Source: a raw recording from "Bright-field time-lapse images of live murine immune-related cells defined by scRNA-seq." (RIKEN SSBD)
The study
The depositors filmed single live mouse cells without labels, then isolated each with an automated cell picker and assigned its type by single-cell RNA sequencing. One set covers three cell lines (T cell, leukemia, hematopoietic progenitor), the other primary blood mononuclear cells.

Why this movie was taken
It is one of many recordings in a collection pairing cell images with sequencing-defined types; it was not chosen for an event. This cell was assigned to the leukemia line; the lines were imaged as a mixture (inferred from the file name). Greyscale transmitted light, one focal plane, Nikon Ti2-E, 20x objective. There is no fluorescent marker; brightness is optical contrast and depends on focus. 30 frames, 1 min apart, 0 to 29 min. The field is a 32 x 32 µm crop, enlarged 4x to 0.08 µm per pixel with one fixed contrast; no frames were dropped or averaged. The crop appears to be re-centred on the cell (inferred), so travel across the dish cannot be read. No treatment, stimulus or control is recorded; medium, temperature and substrate are unknown.

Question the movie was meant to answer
No specific question is recorded; for description, do the cell's outline, surface and visible interior change over 29 min, and if so how and when?

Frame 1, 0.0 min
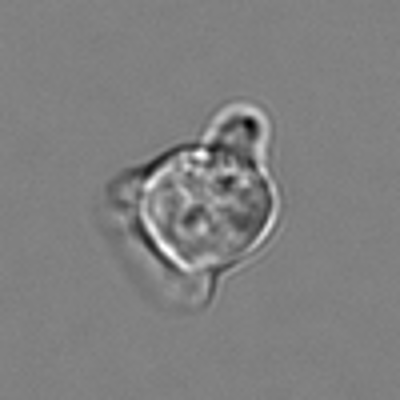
This leukemia-line cell already looks polarised, with a thin, broad sheet spread on one side and a thick, blunt knob on the other. In other leukocytes, branched actin polymerisation pushes out such flat sheets (lamellipodia). Myosin II squeezes the actin cortex beneath the membrane, rounding the body, and at the rear it helps gather a knob called a uropod. Where membrane detaches from the cortex, pressure instead inflates a bleb.

The compact body, about 10 µm across, has a sharp refractile edge, so its membrane is probably intact. Its mottled interior must include nucleus and organelles, but without a label I cannot assign individual dark or bright spots; many such cells have a large nucleus filling most of the body. The faint sheet fits a thin lamella lying near the substrate, slightly out of the body's focal plane. The knob, about 4 µm wide, is continuous with the body and holds a dense inclusion, which favours a cytoplasm-filled uropod over a fresh, clear bleb, although an attached fragment is possible.

No stimulus is recorded, so the movie tests only the cell's own shape dynamics. A lamella should ruffle or advance within minutes, a bleb should retract in about one or two, and a uropod should persist opposite the front.

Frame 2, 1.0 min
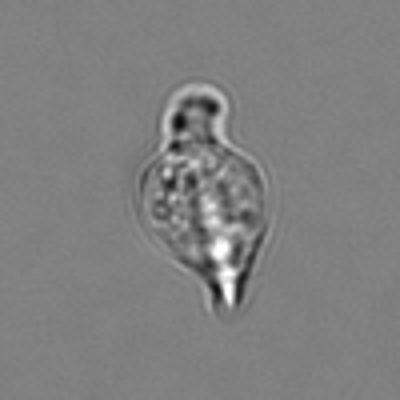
The cell has travelled about 7 µm in a minute, measured against the faint static texture of the background, and drawn its shape onto one axis. The broad sheet is no longer visible, and the body now narrows into a tapered process about 4 µm long, opposite the knob. The cell advanced roughly toward the side where this taper now points, while the knob swung by about 30° and stayed on the trailing side. That is the first hint that the knob is the rear, although one step cannot establish it. The sheet probably folded or retracted as actin assembly slowed locally and the cortex contracted. Rolling could also turn a sheet edge-on and give a similar strongly refractile spike, and one interval cannot separate these.

The knob persists at about the same width, with several dense inclusions where one stood out before. That weakens the transient-bleb reading and suits a cytoplasm-filled uropod. The granules throughout the body look rearranged, fitting cytoplasmic flow or rotation, but a focus shift would also change their contrast. The body remains about 10 µm wide with a continuous outline, so nothing suggests rupture.

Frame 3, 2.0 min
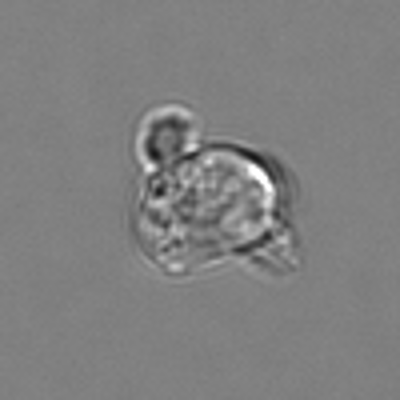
The cell has given up its spindle shape within a minute. The body is rounded again, about 11 µm across, and the strongly refractile taper is replaced by a thin, creased flap about 4 µm long, still roughly opposite the knob. The flap resembles a lamella that is ruffling or folding, so the taper was more likely a sheet folded or seen edge-on than a tether stretched from an anchored tip. Actin assembly is probably remodelling it, though rolling could also turn it into view.

The knob has kept its size but its neck has narrowed, perhaps because cortical myosin is tightening there; a tilted view could look similar. Lasting beyond two minutes further disfavours a single transient bleb. Dense granules now lie mainly in the body beside and below the knob, while the flap side is smoother, with a sharply curved refractile border. A large nucleus pushed toward the flap could explain this, as in other polarised leukocytes, but no label identifies it.

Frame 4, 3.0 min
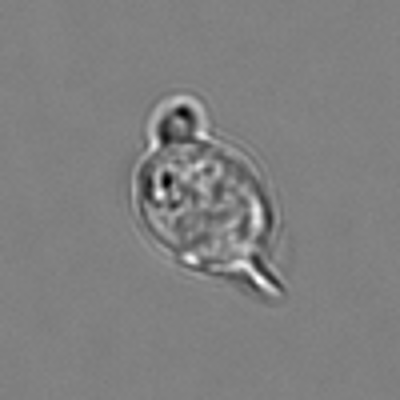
The cell has advanced about 5 µm in a minute and narrowed back onto one axis, much as it did at 1 min. The creased flap is now a straight, strongly refractile process about 4 µm long and 1-1.5 µm wide, and the body is a smoother oval of roughly 9 by 11 µm. The step runs straight away from the knob, so the process leads and the knob trails, as a lamella and uropod would. Rolling about the knob-process axis cannot carry a cell along that axis, so crawling is more likely to provide the movement, although such rolling could still turn the sheet. Going from taper to flap and back within two minutes suggests one persistent thin sheet, alternately folded and open or seen edge-on and face-on, rather than a new protrusion each time. Actin remodelling could fold it.

The knob persists but sits closer to the body on a relatively broad base, so the neck narrowing I described at 2 min did not progress; pinching off now looks less likely. A very dense granule remains beside the knob, suggesting that this side is still organelle-rich, although its stronger contrast may be focus. The continuous outline shows no sign of rupture.

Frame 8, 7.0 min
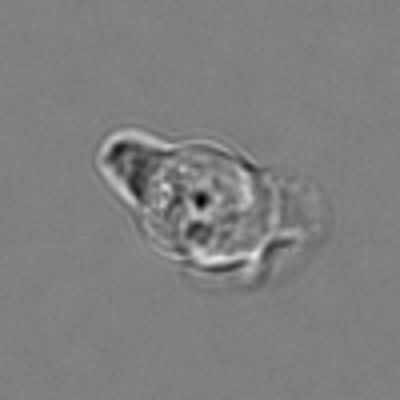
The cell crawls about 15 µm with its sheet in front and its knob behind, steering as it goes. The refractile process first lay along the flank as a thick fold, which shortened by 5 min. A broad, creased sheet spread from the same end at 6 min, and by 7 min it reaches about 4 µm beyond the body and wraps part of the flank. This supports one sheet folding and unfolding, probably through actin assembly and ruffling, although tilt could still exaggerate the change.

The knob and sheet turned together by roughly 45° while staying opposite, and each minute's step pointed nearly straight away from the knob. The turn is therefore better read as a polarised cell changing heading than as a passive pivot, and the knob's trailing position favours a uropod. By 7 min the knob had lost its neck and become a wedge about 5 µm wide at its base. Body and knob cytoplasm now look continuous, which argues against an attached fragment and fits a relaxing or refilling uropod. Dense granules moved from beside the knob toward mid-body, perhaps by cytoplasmic flow or rolling, but I cannot follow each one with certainty.

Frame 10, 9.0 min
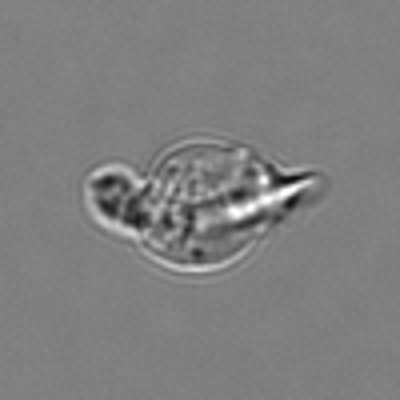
The cell swerves and speeds up, covering about 3 µm by 8 min and then about 10 µm in the next minute, while its sheet folds again. The broad sheet of 7 min narrowed to a tapered flap by 8 min, and a thick refractile fold ran from it along one flank. By 9 min the sheet is a sharp process about 4 µm long, continuous with a straight ridge running some 6 µm over the body. A flank fold carried onto the face by rolling would look like this, though a newly formed fold or internal bundle is possible. Actin-driven folding probably contributes too, since rolling alone need not crease the sheet.

The knob rounded behind a sharp neck at 8 min, then lengthened and bent by 9 min, with dense granules continuing into the body. The neck loss I read at 7 min was therefore temporary: either cortical contractility fluctuates there or the viewing angle changes. The knob and sheet stay at roughly opposite ends as their axis turns a further 20-30°. The heading changes by about 60°, more than the axis does, and the knob remains on the trailing side, so the bent knob may be a rear still coming round behind a turning front.

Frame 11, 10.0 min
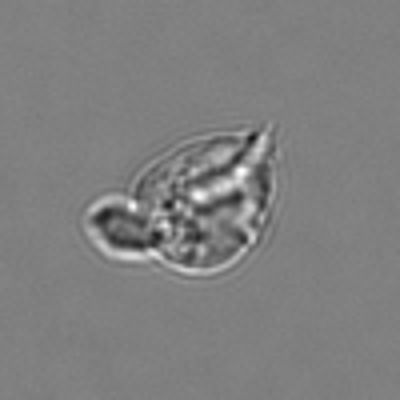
The cell keeps moving fast, about 9 µm in this minute, in the direction its process points, while partly reopening its sheet beside a fold that stays in place. The process that stood about 4 µm clear of the body at 9 min is now mostly flanked by membrane, leaving only a short tip. A thin, creased margin fills the side beside it, making the body leaf-shaped and about 11 µm across. The ridge over the body persists but is bent and broken into segments. That suits a creased membrane sheet better than a rigid internal bundle. Actin-driven ruffling is the likely cause, though rolling could bring the folded sheet over the body and expose its margin.

The knob has straightened into a smooth stub about 4-5 µm wide. Its granules stand out less, with dense ones now at its base, perhaps through flow into the body or a focus change. The process swung by roughly 35-40° and the knob by about 20° in the same sense, so the axis bent as it turned. Unequal turning means rigid in-plane rotation alone cannot explain the change. A front that steers while the rear follows would do this, and the knob stays on the trailing side.

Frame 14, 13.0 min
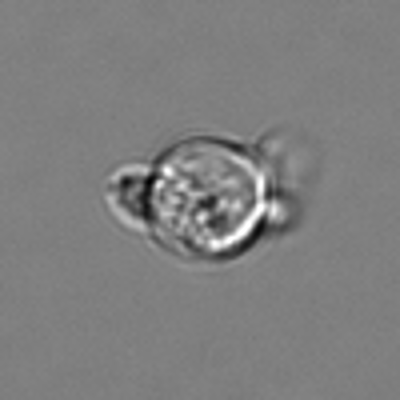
The cell advances about 10 µm with its sheet leading, then rounds up and nearly stalls within a minute. At 11 min a thick fold still runs along one flank. By 12 min the sheet is flattened into a broad fan with a creased margin, spreading body and sheet together to about 12-13 µm. By 13 min the body is a compact sphere of roughly 10 µm, with only two blurred lobes opposite the knob, and the cell has moved less than 2 µm, no longer along its axis. Actin-driven unfolding probably produced the fan. Cortical contraction by myosin II could then round the body and gather the sheet, and losing the spread front would fit the stall.

Tilt is a strong alternative. The body's edge contrast has reversed while the knob's has not, so a simple focus shift of the whole field is unlikely; the body has probably changed height or thickness. The lobes may be the sheet swung out of focus, although blebs are possible.

The knob widened into the body at 11 min, regained parallel sides at 12 min, and is now a short wedge behind a sharp boundary. It stays opposite the sheet or lobes, so polarity survives rounding.

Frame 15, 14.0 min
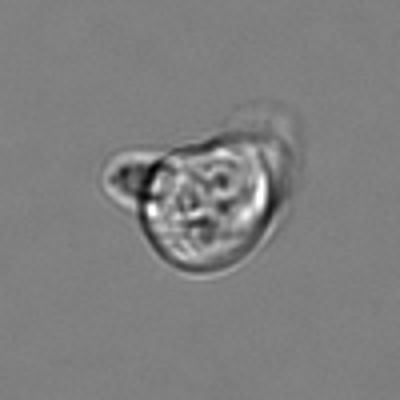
The cell loses its spherical shape within a minute and bends, with knob and sheet drawn toward one flank while the body bulges on the other. The flank between them has flattened into a slightly concave edge. The knob and sheet shifted in opposite senses around the body, leaving them roughly 120° apart, which rigid in-plane rotation cannot do. Uneven cortical contraction could shorten that flank and push cytoplasm to the other side. Tipping of the cell could also bring both ends into view on one side.

A faint, continuous veil about 2-3 µm wide now wraps the far corner in place of the two lobes. They were therefore probably parts of the same sheet lying out of the focal plane rather than separate blebs, although blebs could have retracted between frames.

The knob is a little narrower and still sharply bounded at its base. Dense granules are now spread across mid-body, fitting either cytoplasmic flow or tipping. The outline remains continuous, so nothing suggests rupture.

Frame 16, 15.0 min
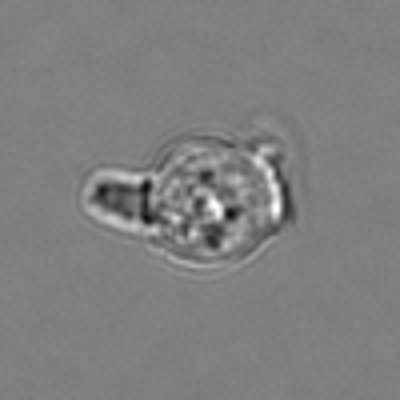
The cell straightens out of its bend within a minute and puts out a longer knob. The concave flank bulges outward again, restoring a rounded body about 10-11 µm across, and the knob swings back to lie roughly opposite the sheet. Relaxing cortical tension on that flank could do this, so the bend at 14 min was a brief distortion rather than lost polarity.

The knob lengthens from about 3.5 to 5.5 µm with little change in width, perhaps as cytoplasm is squeezed into it. A knob that had pointed out of the focal plane and tipped back would also look longer. The body's weaker edge contrast suggests that its height or focus also changed. A straight dark band now crosses the knob's base without narrowing its outline, so it may be a cortical or membrane fold and is not evidence of pinching off.

The veil has gathered into a small refractile fold and a thin cap on the far side, supporting one foldable sheet over separate blebs, though tilt probably contributes.

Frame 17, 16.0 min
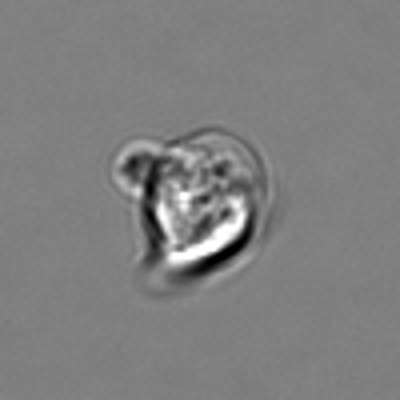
The cell contracts, bends and probably tips within a minute, ending the straight posture of 15 min. Overall length falls from about 17-18 to 14-15 µm, its shortest so far, and the body recoils by about 4 µm toward its knob side instead of advancing away from it. Cortical contraction with the front losing its hold could pull the cell back like this. The knob shortens from about 5.5 to 3-3.5 µm and rounds up while its width barely changes. Either contraction drove its contents back into the body, or the knob now points out of the focal plane.

The body's flank away from the knob has become a thick, strongly refractile edge, while its opposite border stays thin. Such one-sided contrast fits a body tilted or heaped up on one side better than a focus shift of the whole field. The small fold has gone, and a faint margin follows the refractile flank to a blurred tail roughly 90° from the knob. This may be the sheet swept around the body, but I cannot follow it between frames, and a new protrusion is possible.

The dark band at the knob's base now continues as an edge some 8 µm long beside the body, which supports a fold or body border over a pinching ring.

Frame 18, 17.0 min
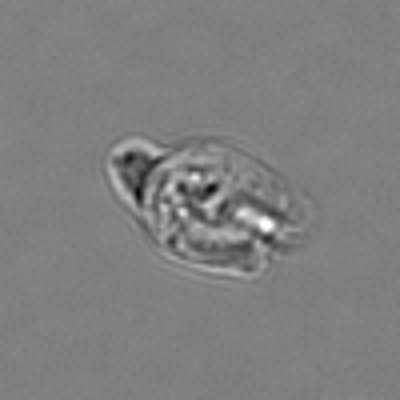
The cell flattens and elongates within a minute, reopening its sheet opposite the knob. The thick refractile flank of 16 min has disappeared, and body and sheet together now form a low-contrast leaf; with the knob the cell is about 17-18 µm long. Loss of that one-sided edge fits a heaped or tilted body settling flat, with actin assembly probably unfolding the sheet and relaxing cortical tension letting the body spread. Tipping alone could also expose a sheet already extended out of the focal plane.

The sheet's far margin is faint. A short refractile ridge, probably a remaining fold, separates it from a blunt lobe along the other flank. The blurred tail has gone, so it was more likely part of this sheet than a new lasting protrusion.

The knob barely changes direction but broadens into a wedge whose outer side runs smoothly into the body, again fitting a continuous uropod. The band at its base now curves around the rounded body, favouring a body border over a pinching ring.

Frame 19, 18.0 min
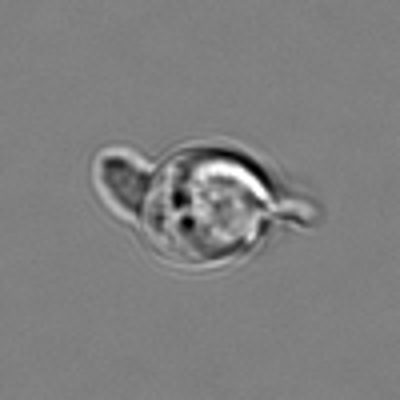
The cell's body rounds up again within a minute of spreading, but this time the whole cell does not shorten. The leaf gives way to a nearly circular body about 10 µm across, and the broad sheet and blunt lobe are replaced by one slender process about 4 µm long, joined to the body by a narrow base. Because that process reaches beyond the old sheet margin, overall length rises slightly, to about 18-19 µm. Cortical contraction by myosin II may round the body while the sheet folds up and extends as a spike, though tipping could turn the sheet edge-on. This differs from 13 min, when rounding shortened the cell.

A thick refractile arc returns along one flank, now running into the base of the process. It could therefore be a sheet fold wrapped against the body, rather than only the heaped or tilted body I proposed at 16 min.

The knob changes from a wedge into a parallel-sided stub about 4 µm wide, with notches on both sides of its base, as expected if the body rounds beside it. Two dense granules lie on the knob side and a finer-textured region on the process side, which would fit a nucleus there but cannot identify one.

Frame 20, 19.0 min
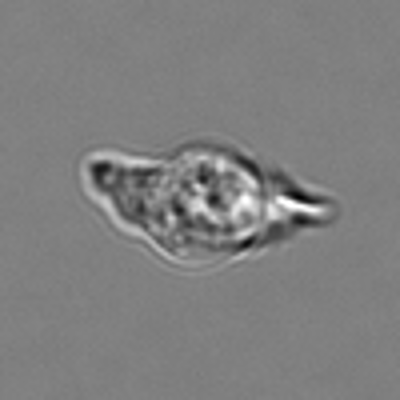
The cell stretches along its knob-sheet axis within a minute of rounding, from about 18 to 20 µm overall, while both ends stay roughly opposite. The knob changes from a parallel-sided stub to a tapering wedge about 7 µm long. Its notches and basal boundary are gone, and granular texture runs unbroken into the body, as expected if the cortex relaxed at the neck and cytoplasm entered the knob. This again favours a continuous uropod, though tipping could also hide the boundary.

The slender process becomes a broad-based, tapered sheet about 6 µm long around a central refractile ridge. The flank arc shortens as this membrane appears, supporting a fold partly unwrapped from the body, probably by actin-driven ruffling. A rounded border still crosses the sheet's base, so the body remains bulky while its ends extend.

Dense granules and bright patches now overlie the fine-textured region I considered nuclear at 18 min, weakening that placement, although they could lie above or below a nucleus.

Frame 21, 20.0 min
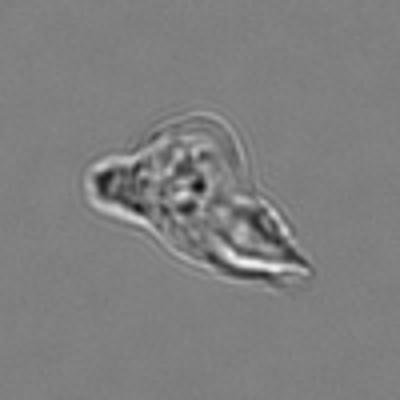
The cell bends within a minute, repeating the distortion of 14 min, while its sheet opens wider. The knob and sheet swing in opposite senses, leaving them about 140° apart. The flank between them straightens, and the body bulges on the other side. Uneven cortical contraction could shorten one flank and displace cytoplasm, since rigid in-plane rotation cannot do this, although tipping may contribute.

The bulge has a smooth, granule-poor rim about 2-3 µm wide inside a faint arc. It could be a broad bleb or spreading membrane, but a body surface lying out of focus would look similar.

The sheet becomes a pointed leaf about 6 µm across, and its ridge shifts from the middle to one edge as a fold about 8 µm long. The rounded border at its base is lost, so the body has probably flattened or tilted there while actin ruffling unfolds the membrane. The knob shortens to roughly 4-5 µm but still flares smoothly into the body, so its extension at 19 min was brief.

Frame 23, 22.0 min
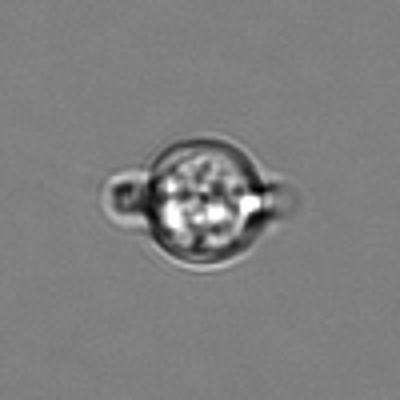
The cell surges forward and then rounds up. It straightens out of its bend and advances about 11 µm by 21 min, sheet first with the knob directly behind, after moving little since the rounding at 13 min. It is then a spindle about 22 µm long, its knob extended to roughly 5-6 µm and its sheet folded into a narrow, ridged process. A minute later the body is a sphere about 10 µm across, and the whole cell spans only about 16 µm. Most of that shortening comes from the sheet end, which withdraws by about 5 µm while the knob's tip edges forward by about 1-2 µm. Cortical myosin II contraction with a poorly anchored front would do this, as at 16 min; part of the sheet may also have left the focal plane.

The 20 min bulge and its granule-poor rim have gone by 21 min, fitting either a retracted bleb or a body surface brought back into focus. At 22 min the body's border is dark and the sheet a blurred 3 µm lobe, much as at 13 min, while the knob stays sharp. The body has therefore probably thickened, with the sheet tipped out of focus. Knob and sheet remain opposite, so polarity survives again.

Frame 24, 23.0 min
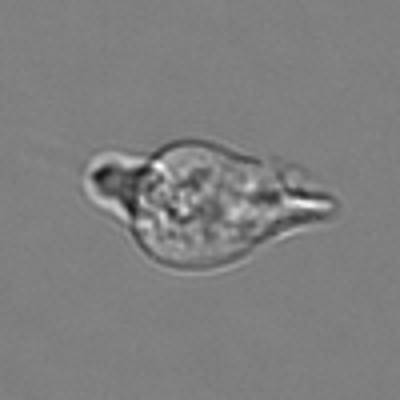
The cell relaxes out of its sphere within a minute and stretches back onto the knob-sheet axis, as after the rounding at 13 min. Its length grows from about 16 to 20 µm while body width stays near 10 µm. The sheet end moves forward by about 6 µm and the knob's tip by only about 2 µm, so the cell lengthens mainly at its front. Its dark rim and bright patches give way to a thin border and fine, low-contrast texture, so the body has probably flattened as cortical tension fell. Such quick recovery argues against rounding as a sign of death.

The blurred lobe is replaced by a tapered sheet about 5-6 µm long with a sharp refractile ridge and a faint membrane beside it. Part of the gain may be the sheet returning to focus, although the whole cell also advances by about 4 µm, so real extension probably contributes. The body border fades into this membrane on one flank, as expected if they are continuous.

The knob tilts by roughly 10-15° and flares into the body, but its interior looks more blurred, so tipping probably contributes. A very faint line now runs outward behind the knob, perhaps a thread left along the cell's path. Granules are coarsest on the knob side.

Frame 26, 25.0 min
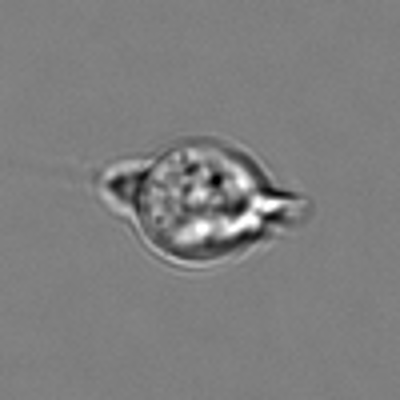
The cell surges and then stops as it rounds. By 24 min it has advanced about 9 µm with both ends moving together, and the tapered sheet has collapsed into a narrow, forked process about 4 µm long, while overall length stays near 20 µm. By 25 min it has moved less than 1 µm further; the body is nearly round, the knob has shortened from about 4.5 to 3.5 µm and become conical, and the length has fallen to about 17-18 µm. The knob's tip still advances by 2-3 µm in that minute while the front stands still, so the rear is drawn up toward the body, as myosin-driven uropod retraction would do. Actin remodelling probably folds the sheet before this contraction, though tipping could contribute to both.

A refractile band about 8 µm long now joins the process along one flank, like the arc at 18 min, which fits a sheet fold wrapped onto the body. The densest granules shift from the knob side toward the sheet side, through rolling or cytoplasmic flow.

A faint thread extends beyond the knob's tip through 24 and 25 min, along the path the cell has just travelled. It could be a retraction fibre, which supports a uropod, or a thread of attached debris.

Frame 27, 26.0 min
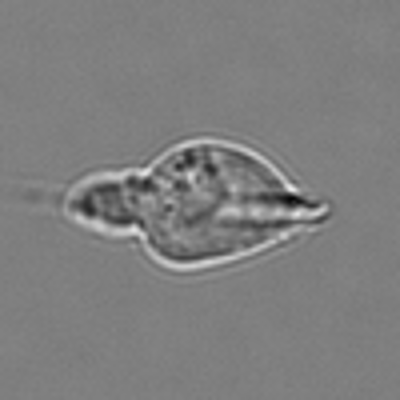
The cell surges about 10 µm forward within a minute as it relaxes out of its rounded shape. It lengthens from about 17 to 21 µm while body width stays near 10.5 µm, because the front advances by about 12 µm and the knob's tip by only about 7 µm. The knob trails on a stretched rear, growing from about 3.5 to 6 µm long and widening to about 5 µm. Its basal boundary is gone and granules run through the notched neck, so cytoplasm has probably entered as cortical tension fell, though tipping could also lengthen it.

The body now tapers smoothly into the sheet, and the flank band is replaced by a straight ridge about 9 µm long on the axis. This fits a wrapped fold opening around a remaining crease, through actin remodelling or rolling. Dense granules lie toward the knob again, leaving the sheet side smoother.

The faint thread beyond the knob is now a clearer strand, reaching at least 5 µm to the edge of the view. It shifts with the knob and lies along the path just travelled, making a fixed background artefact less likely and favouring a trailing membrane tether or retraction fibre, although attached debris remains possible.

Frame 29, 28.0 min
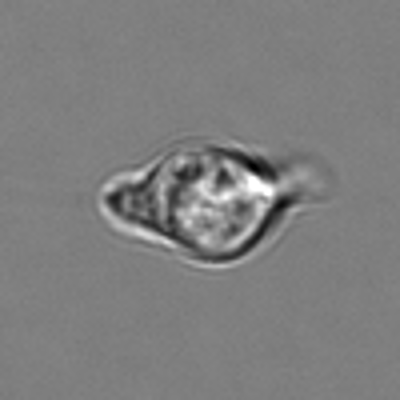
The cell contracts in two steps and halts, ending in another compact, thickened body. By 27 min overall length falls from about 21 to 17-18 µm and the knob shortens from roughly 6 to 4 µm, while the sheet stays sharp with two diverging ridges. The front withdraws by about 3 µm and the knob's tip draws in by about 2 µm, so both ends give way. One flank bulges with a strongly refractile arc. By 28 min the body is nearly round, about 9-10 µm across with a dark border toward the sheet, now a blurred lobe about 4 µm long.

Over the two minutes the cell slips back by about 3 µm toward its knob. Cortical contraction without a firmly held front could cause this. It probably begins unevenly, heaping one flank before the body rounds and tips the sheet out of focus; rolling could contribute. The knob shortened before the sheet changed much, so the sheet-first order at 25 min is not fixed. The 27 min arc coexists with a separate sheet, favouring a heaped flank over a wrapped fold, at least here.

The knob regains about 5 µm as a sharp cone opposite the lobe, so polarity persists. The strand beyond it fades to a faint line, through stretching, detachment or defocus.

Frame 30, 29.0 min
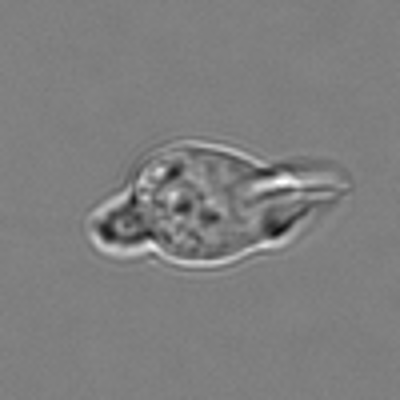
The cell surges about 9 µm forward within a minute as it relaxes out of its rounded state and stretches along the knob-sheet axis again. Length rises from about 19 to 21 µm, with body width near 10 µm, because the front gains about 11 µm and the knob's tip about 8 µm. The dark border and bright patches give way to a thin outline and low-contrast interior, so the body has probably flattened as cortical tension fell.

The blurred lobe is replaced by a pointed sheet about 7 µm long with a sharp ridge and a faint margin, as after 22 min. This favours one persistent sheet returning to focus and unfolding, and the forward surge suggests that real extension adds to it.

The knob turns from a cone into a blunt stub with notches on both sides, holding a ring-like inclusion. Texture still runs through its neck, so pinching off is unlikely. Granules crowd the knob side, leaving the sheet side smoother. The strand behind the knob remains only as a very faint line.

Over 29 min the cell keeps its outline and polarity while repeatedly rounding, extending and crawling with the knob behind; without labels, the parts played by contraction and tipping remain unseparated.

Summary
This leukemia-line cell behaves as a persistently polarised, crawling cell that keeps changing shape. A thin, foldable sheet at one end resembles a lamella, and a thick, granule-containing knob at the other resembles a uropod. The background's faint static texture shows how the view moved with the cell: it travelled about 88 µm net along a path of roughly 128 µm. In 16 of the 17 one-minute steps of 3 µm or more, it headed within 35° of straight away from the knob, so the knob is the rear, as in migrating T cells (PMC2808253). Known leukocyte biology suggests that actin assembly unfolds and ruffles the sheet while myosin II tightens the cortex and rounds the body; neither was measured here.

Movement comes in bursts. The cell advances for the first 12 min, fastest from 8 to 10 min as it turns. It nearly pauses from 12 to 20 min (about 5 µm net), then makes steps of 9-11 µm per minute at 20-21, 23-24, 25-26 and 28-29 min. The sheet is open at 0 min, folds by 1 min, and reopens or refolds repeatedly. The cell is compact at 13, 16, 22, 25 and 28 min, and its body also rounds at 18 min without shortening. Overall length varies between about 14-15 µm (16 min) and 22 µm (21 min). The cell bends at 14, 16 and 20 min, then straightens. The knob changes length and neck shape but never disappears. Rolling or tipping probably contributes throughout. The outline remains continuous, with no visible division, rupture or lasting loss of polarity.

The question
The outline, surface and visible interior all change, in most one-minute intervals. The movie answers the descriptive question clearly for outline and only partly for surface and interior. Outline changes are clearest between the broad sheet at 0 min, the spindle at 9 min, the compact sphere at 22 min and the elongated cell at 29 min. Folds and ridges show at 9 and 29 min, and a one-sided refractile flank at 16 min. Granules redistribute, but I cannot follow them individually, and tilt or focus changes their contrast. Travel can be recovered, although slow drift of about 1 µm per minute cannot be excluded. The movie cannot show the cause or type-specificity, because it has no marker, depth information or stimulus. Another leukemia-line cell from the same plate shows a similar lasting knob, folding sheet and travel, but a second one, from another plate, barely travels.

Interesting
1. Late in the movie, compact states with little or backward movement (22, 25, 28 min) are followed within one or two minutes by steps of 9-10 µm. At 22 and 27 min the front withdraws; at 25 min the rear is drawn forward. T cells in collagen alternate rear retraction and front extension about every 100 s (PMC9090490), too fast for one-minute sampling to follow. I am confident of the bursts, not of a rhythm or its cause. Faster 3D imaging with a myosin reporter, with and without blebbistatin, would test this.

2. The knob trails for 29 min, and a faint strand extends behind it from about 23 min, clearest at 26 min and still barely visible at 29 min. I am fairly confident of a uropod, and moderately confident that the strand is a retraction fibre or membrane tether. Staining for phosphorylated ERM proteins and CD44, plus a membrane dye, could identify both.

3. The sheet repeatedly folds around a ridge and blurs when the body rounds (13, 22, 28 min), yet leads again afterwards. One lasting sheet lifting out of focus seems likely, but new protrusions remain possible. Volumetric F-actin imaging could follow its continuity, and Arp2/3 inhibition could test whether branched actin maintains it and drives the surges.

